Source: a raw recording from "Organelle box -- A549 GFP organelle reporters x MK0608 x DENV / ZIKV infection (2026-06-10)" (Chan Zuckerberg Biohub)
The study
Live human A549 lung adenocarcinoma cells carry one GFP organelle marker and one mCherry virus reporter. Wells are uninfected or infected with dengue or Zika virus, with MK-0608 (an inhibitor of viral genome replication) or DMSO vehicle.

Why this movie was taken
It is one of 16 fields of the Zika virus plus DMSO condition, to be compared with MK-0608 and uninfected wells; it was not chosen for what it shows. Top left: GFP-TOMM20, mitochondrial outer membrane (maximum projection, possibly not the whole cell depth). Top right: label-free phase, one plane. Bottom left: mCherry pAL17, a ZIKV translocation sensor; from general knowledge, such sensors are anchored in the endoplasmic reticulum and enter the nucleus once cut by viral protease. Bottom right: merge, GFP green, mCherry magenta. Spinning-disk confocal, 0.352 µm per pixel. Four frames, at 0, 6, 12 and 18 h after the first; filming began a few hours after virus addition, dose not given. Fluorescence has gamma 0.7 and fixed contrast; bright parts can saturate. Bleaching, drift and focus are uncorrected. Cells can move, divide or detach unseen between frames.

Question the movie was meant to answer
Do the sensor's distribution, the mitochondria and the cells' appearance change over 18 h in Zika-infected, vehicle-treated cells, and if so, when and in which cells?

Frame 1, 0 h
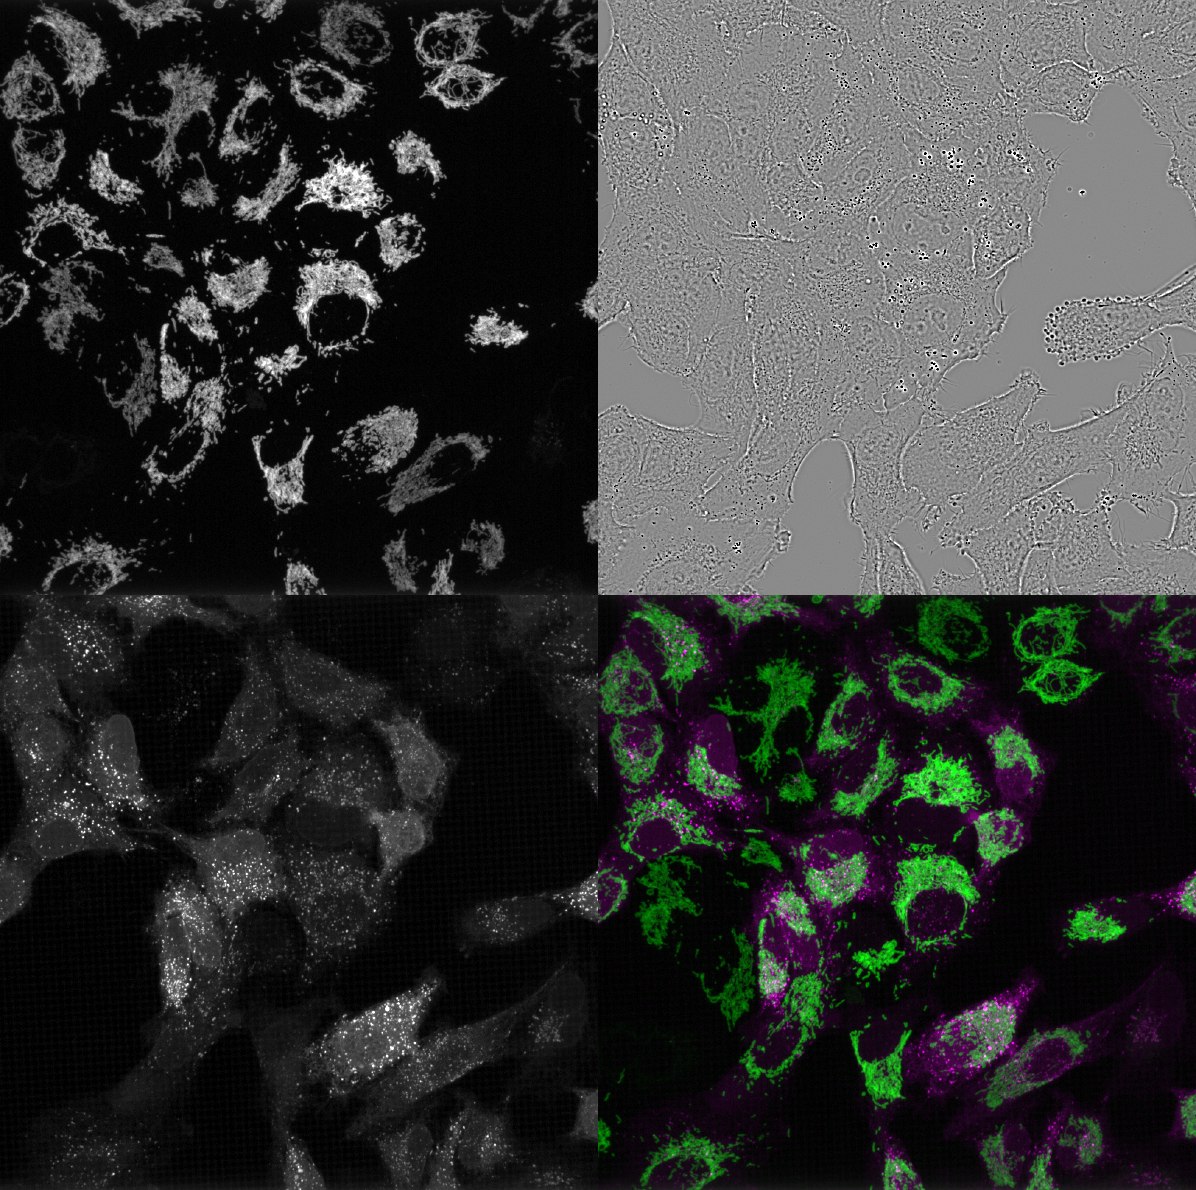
These A549 lung epithelial cells are potential Zika hosts. In a productive infection, viral RNA is translated at the endoplasmic reticulum, where the viral NS2B-NS3 protease cuts the polyprotein and the virus remodels the membranes into replication sites. The pAL17 sensor should exploit that protease: uncut, it stays on the ER, and once cut, its mCherry part moves into the nucleus. TOMM20 marks the mitochondrial outer membrane, so it reports whether the network holds its shape. With only DMSO present, replication is not blocked by drug.

A few hours after virus addition, the cells look largely healthy: they are spread and joined in a sheet with gaps, and none is clearly rounding up. Mitochondria form dense, mostly tubular networks around the nuclei, with short pieces at the periphery. The sensor is mainly cytoplasmic and its level varies widely between cells, some having almost none, so those cells could not report infection. Its bright puncta are probably mCherry accumulated in lysosomes or aggregates. A few nuclei, notably in the left of the sheet, already carry smooth signal as strong as their surroundings; this could be early cleavage or baseline leakage, and one time point cannot decide. Clusters of refractile droplets or vesicles in some cells are likewise not evidence of infection by themselves.

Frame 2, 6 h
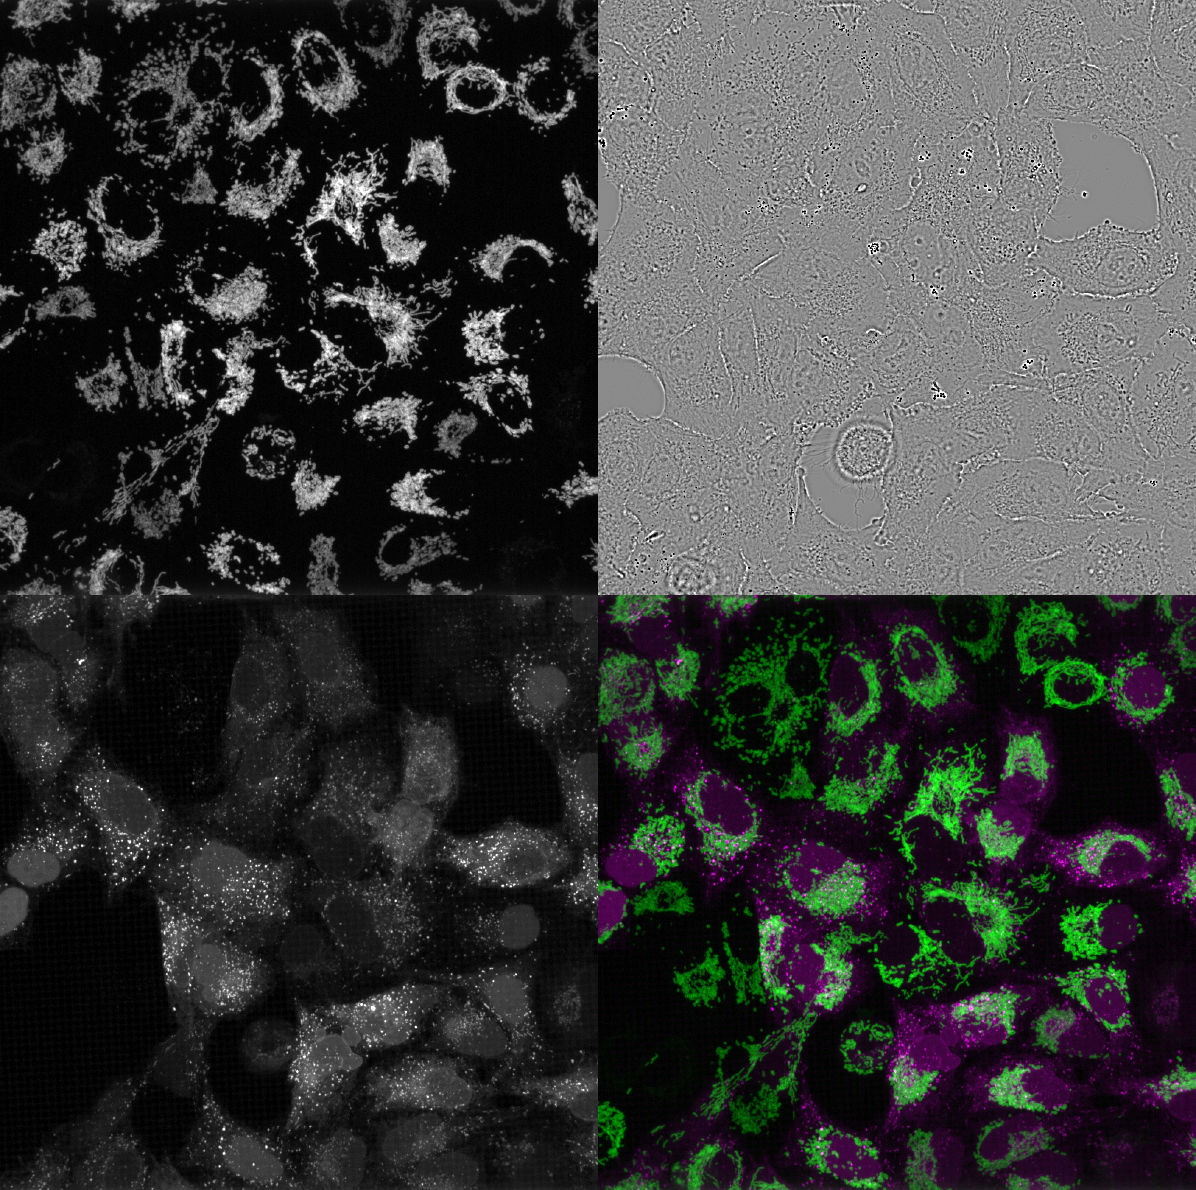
Zika protease has probably begun cutting the sensor in a subset of cells. Several nuclei now carry smooth mCherry clearly above their own cytoplasm: at the left edge of the sheet, at its upper right, right of centre and among the lower cells. With a similar sensor, translocation began about 8 h after dengue infection of another cell line (PMC9640912), so this timing is plausible. The response is uneven: the spindle-shaped cell beside the shrinking gap keeps most of its sensor outside the nucleus, and sensor-poor cells remain uninformative. Baseline leakage, or mixing when the nuclear envelope opens at division, is a weaker explanation, because sampled uninfected fields and one infected MK-0608 field show no such rise by this time.

Cells with sensor-rich nuclei stay spread, with largely intact perinuclear mitochondria. One sensor-poor cell at the upper left now has shorter, scattered mitochondria, so that change cannot be tied to infection. One lower nucleus is lobed while its sensor is still largely cytoplasmic, so an irregular nucleus need not follow cleavage. The sheet has closed most of its gaps, from about 13% to 3% of the field, by migration and perhaps division. A rounded cell beside the lower gap, its mitochondria ringing a clear centre from which sensor is also excluded, is probably mitotic rather than dying.

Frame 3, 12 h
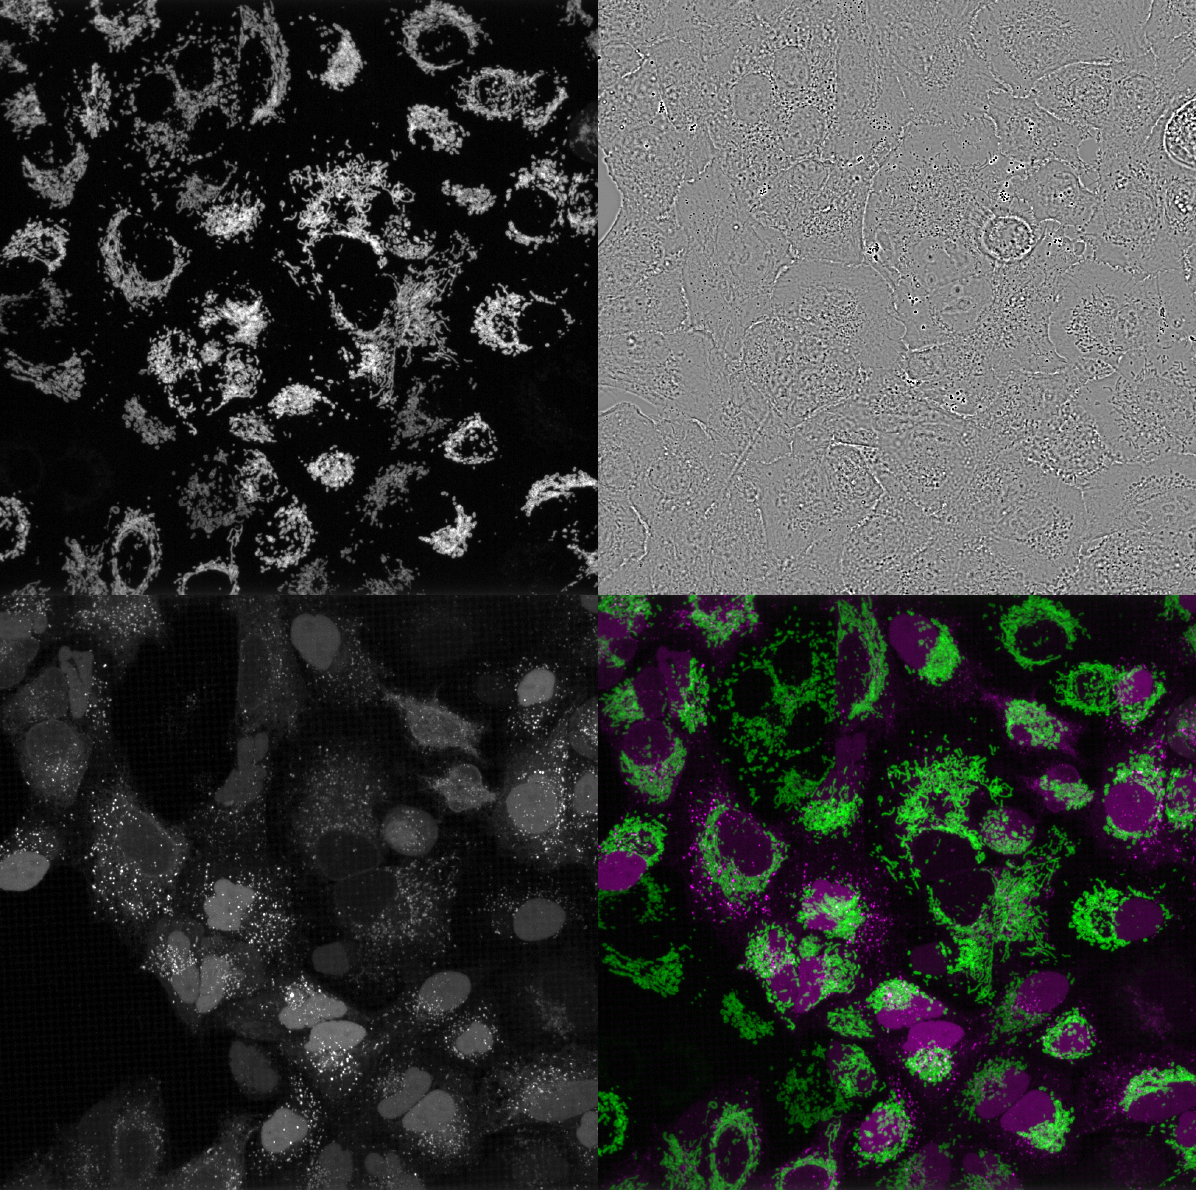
Sensor cleavage has probably spread to more cells and gone further in them. Many more nuclei, especially through the centre and lower right of the sheet and at its top, now hold smooth mCherry well above their own cytoplasm, as expected if Zika translation keeps supplying NS2B-NS3. Sampled uninfected fields and one infected MK-0608 field show no such rise by this time, so replication-dependent cleavage explains it better than leakage or mixing at division. The switch is not synchronous: two large central cells have nuclei darker than their cytoplasm, a spread cell left of them also keeps its sensor cytoplasmic, and so do two small cells at the upper right. Several sensor-rich nuclei lie in close pairs, possibly sisters. Others, near the upper left, are notched or divided into lobes, so nuclear shape is already disturbed in some sensor-positive cells; deformation or faulty division could do this.

Mitochondria have become modestly more broken up across the field, with more free ends per length than at 0 h, a trend absent from the comparison fields. It is not confined to sensor-rich cells: the sensor-poor upper-left cell still has short, scattered mitochondria. The central sensor-excluding cells keep some long tubules.

The sheet has nearly closed, arguing against widespread death. The rounded cell by the lower gap is no longer round there, fitting completed mitosis without proving it. A new rounded cell right of centre carries sensor throughout, brightest in a nucleus that still looks intact; it could be entering or leaving mitosis, or dying.

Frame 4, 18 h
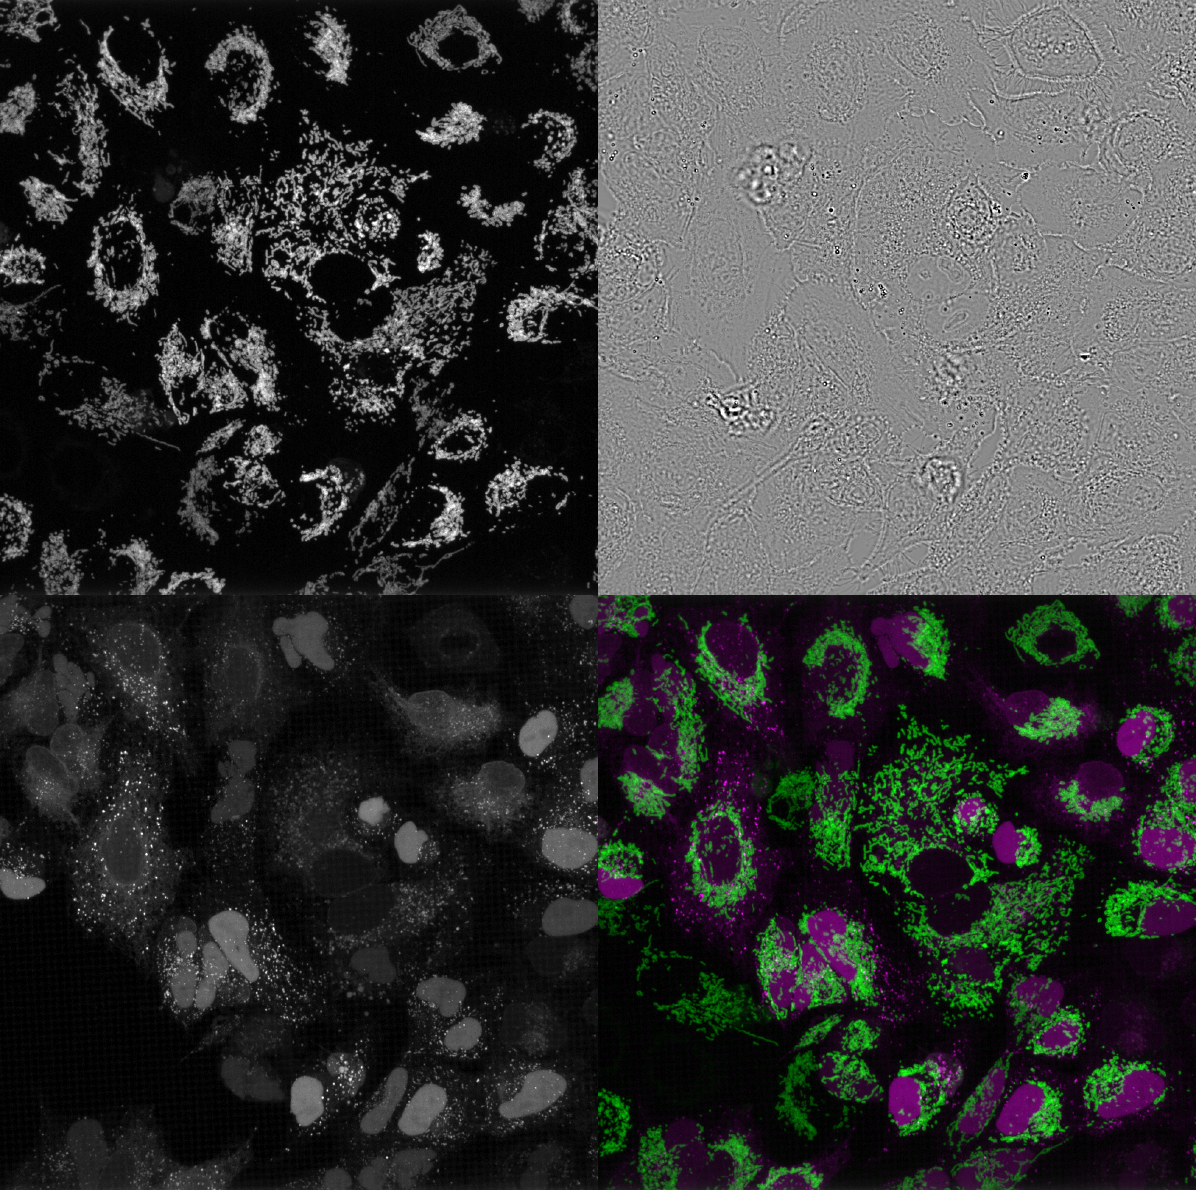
The infection readout deepens in cells that had already switched rather than spreading to many new ones. The number of strongly sensor-rich nuclei is about unchanged, and most that can be followed are as bright or brighter. The two upper-right cells spread out but still have nuclei darker than their cytoplasm, with a reticular, ER-like sensor around them. The two large central cells and several at the upper left also remain unswitched, so they may be uninfected or resisting replication.

The rounded cell right of centre may have divided: two small, compact nuclei with concentrated mCherry now lie where it was, as expected if already-cut sensor is re-imported when nuclei re-form. One lies in a granular, rounded cell, so its health is uncertain. A sensor-poor cell at the top is probably in mitosis: its mitochondria ring a clear centre, a slot there excludes sensor, and retraction fibres anchor its edge.

The nucleus at the top has become lobed, and the lobed upper-left nuclei persist or fragment further, so altered nuclear shape is not an isolated case. Mitochondria of the central pair look more dispersed and perhaps shorter, although they have not switched, which weakens any cell-by-cell link with cleavage.

Cell death is now likely. At least three blebbed, refractile clusters have appeared. The lower one carries sensor puncta and faint TOMM20 where several sensor-rich cells sat, so one of them may have died. The other two lie in sensor-poor areas, and the upper-left cell with scattered mitochondria is gone from beside one. Similar clusters appear in other fields of this well but not in sampled uninfected fields; infection of these particular cells remains unproven.

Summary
Zika virus translates its polyprotein at the endoplasmic reticulum, where NS2B-NS3 protease cuts it. The same protease should free mCherry from the pAL17 sensor and let it enter the nucleus. At 0 h, the A549 cells were spread and had mostly tubular mitochondria. Their sensor was mainly cytoplasmic, although a few nuclei already held as much as their surroundings. By 6 h, several nuclei exceeded their own cytoplasm, and by 12 h many more did, consistent with asynchronous infection. Between 12 and 18 h few new cells switched, while most switched nuclei that could be followed held or gained signal. Two large central cells, two upper-right cells and several on the left still kept sensor out of their nuclei or level with the cytoplasm at 18 h.

Meanwhile the sheet nearly closed by 12 h, through migration and probably division. A rounded sensor-carrying cell at 12 h was replaced by two small sensor-rich nuclei at 18 h, when a sensor-poor cell also looked mitotic. Several sensor-positive nuclei were lobed by 12 h and more so at 18 h. At least three blebbed clusters at 18 h suggest limited death. Mitochondria became modestly more broken up across the field, but most cells kept an organised network.

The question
The movie answers partly. Sensor distribution clearly changes: nuclear enrichment appears in a subset by 6 h, is widespread among sensor-bearing cells by 12 h and persists or deepens at 18 h. Strongly enriched nuclei numbered about 4, 8, 14 and 13 at the four times, against four or fewer in two uninfected fields (one with DMSO, one with MK-0608). One infected MK-0608 field had few until a small rise at 18 h. Viral protease is therefore the best explanation, though an infection stain is needed to assign single cells. Mitochondrial free ends per length rose by roughly a fifth by 12 h, as in another infected field and not in the comparison fields, so a modest infection-associated shortening is likely at field level. It does not mark infected cells: a sensor-poor cell had short mitochondria by 6 h. In other work Zika fragmented mitochondria in neural stem cells by 24 h (PMC7785723). Most cells look spread throughout, with probable death only at 18 h. Six-hour gaps hide exact onset and many cell identities.

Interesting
1. The two large central cells contain sensor but keep it out of their nuclei for 18 h, and other cells also fail to switch. They may be uninfected, slow to infect or antivirally protected. I am fairly sure of the exclusion, not of the cause. NS3 or double-stranded RNA staining, with an interferon-response marker, would separate these.

2. Cytoplasmic sensor puncta peak at 6 h and fall by about a third by 18 h, while nuclei brighten. Their number also falls in another infected field but stays about level in two uninfected ones. Cleavage may deplete the supply that feeds them, or lysosomes may clear them. Confidence is low to moderate, because the brightest puncta also fade without infection, so bleaching or focus contributes. Tracking single cells with a lysosome marker and a non-cleavable sensor would test this.

3. Several sensor-rich nuclei are lobed by 12 h, and another becomes lobed by 18 h, while a possible division suggests that some sensor-positive cells can still complete mitosis. Infection might disturb division or deform nuclei. However, one nucleus was lobed at 6 h before its sensor entered, and lobing also occurs in uninfected cancer cells. Confidence is low to moderate for division and low for a viral effect. Frequent imaging with a histone marker across infected, inhibited and uninfected wells would test both.

